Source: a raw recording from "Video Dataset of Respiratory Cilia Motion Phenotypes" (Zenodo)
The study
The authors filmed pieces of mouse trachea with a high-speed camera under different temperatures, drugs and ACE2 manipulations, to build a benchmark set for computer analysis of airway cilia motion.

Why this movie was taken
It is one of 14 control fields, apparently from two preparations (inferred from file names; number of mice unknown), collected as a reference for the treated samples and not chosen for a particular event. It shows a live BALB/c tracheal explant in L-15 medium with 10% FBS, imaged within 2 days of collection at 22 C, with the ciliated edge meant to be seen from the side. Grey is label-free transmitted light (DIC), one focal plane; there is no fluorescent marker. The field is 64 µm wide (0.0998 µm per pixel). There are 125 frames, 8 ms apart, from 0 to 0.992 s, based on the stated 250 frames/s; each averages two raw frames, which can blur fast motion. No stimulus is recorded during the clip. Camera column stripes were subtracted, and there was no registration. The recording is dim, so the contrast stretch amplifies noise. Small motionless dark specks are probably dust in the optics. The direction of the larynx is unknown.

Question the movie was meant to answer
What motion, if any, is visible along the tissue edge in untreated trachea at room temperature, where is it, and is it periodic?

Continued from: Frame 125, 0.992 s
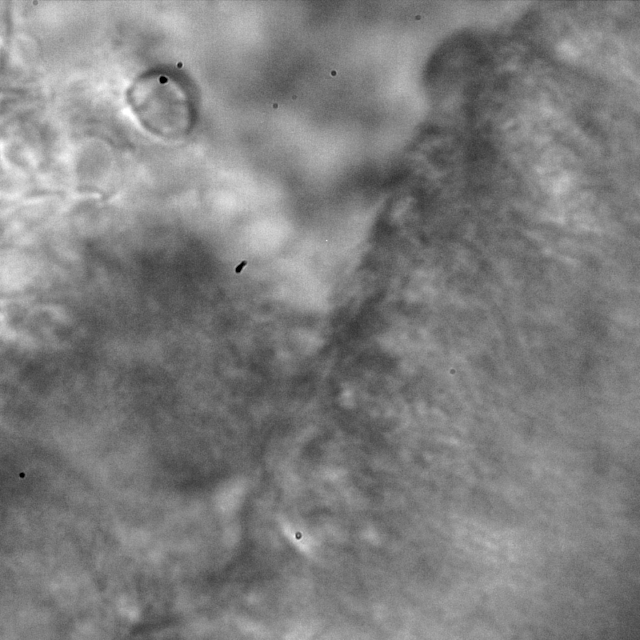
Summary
Multiciliated cells line the mouse trachea, and ATP-driven dynein in their cilia bends the axonemes in repeated strokes that normally move fluid and mucus. Here the cilia along the sloping tissue border very probably beat throughout the second, though no single cilium is resolved. The clearest rhythm is in the bulge on the upper border: its outer edge swings outward and back by 0.3 to 0.6 µm about every 0.14 s (outermost near 0.05, 0.18, 0.30, 0.45, 0.59, 0.73 and 0.86 s), about seven times per second. Under it, pale material swept down the slope at about 0.70 to 0.73 s and 0.88 to 0.94 s and back up at about 0.74 to 0.80 s, a cycle of roughly 0.2 s. On the lower slope, bundles frayed, lay along the border and sometimes folded into a smooth edge around a pale patch (0.544 and 0.736 s), at uneven intervals. Explant drift does not explain this: deep tissue stayed within about 0.05 µm, and the rounded body across the cleft kept its place apart from a tremble of less than 0.2 µm. I saw no lasting change in activity and no transported particle, so the cilia's effect on flow is unknown.

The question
Largely answered. Motion is clear and runs along the whole border: in the bulge, below it, on the lower slope, and about as strongly where the border continues below the cleft. Texture several micrometres deeper flickers weakly. The motion is definitely periodic in the bulge, at about 7 per second over seven cycles. The small pale ring at the top of the lower slope recurs at about 8 per second, less strongly. The other fringe patches change mostly at about 3 to 9 per second, without a single peak that stands out from irregular fluctuation; little of the motion lies at 10 to 13 per second. The flares below the bulge about 0.1 s apart probably count half-cycles. Rates depend on the stated 250 frames/s. Stroke direction and any travelling wave are not established.

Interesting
The rhythm is slow for room temperature. In the same medium at 22 to 24 C, mouse tracheal cilia beat at 12.6 ± 2.3 Hz [PMC4199259]. Two other control fields from this dataset, measured the same way, also had their strongest motion at only about 3.5 and 5.8 per second. Storage for up to two days or local damage could slow the cilia, or overlapping bundles could hide the true beat. Confidence is moderate for the low rates and low for the cause. Fresh tissue filmed beside stored tissue would tell.

The bulge keeps its own rhythm. The patch just below it does not follow it closely, so cilia on the bulging cell or behind it may drive the swing rather than those neighbours. Confidence is high for the rhythm and low for the driver. Membrane- and cilium-labelled imaging, with dynein inhibited in some samples, would separate the two.

Under the bulge, the two downward sweeps looked faster (about 90 µm/s) than the upward return (about 40 µm/s), as effective and recovery strokes would. Confidence is low: there are few passes, and bundles brightening in turn could mimic a sweep. Longer recordings with a known larynx direction and single cilia in focus would test it.

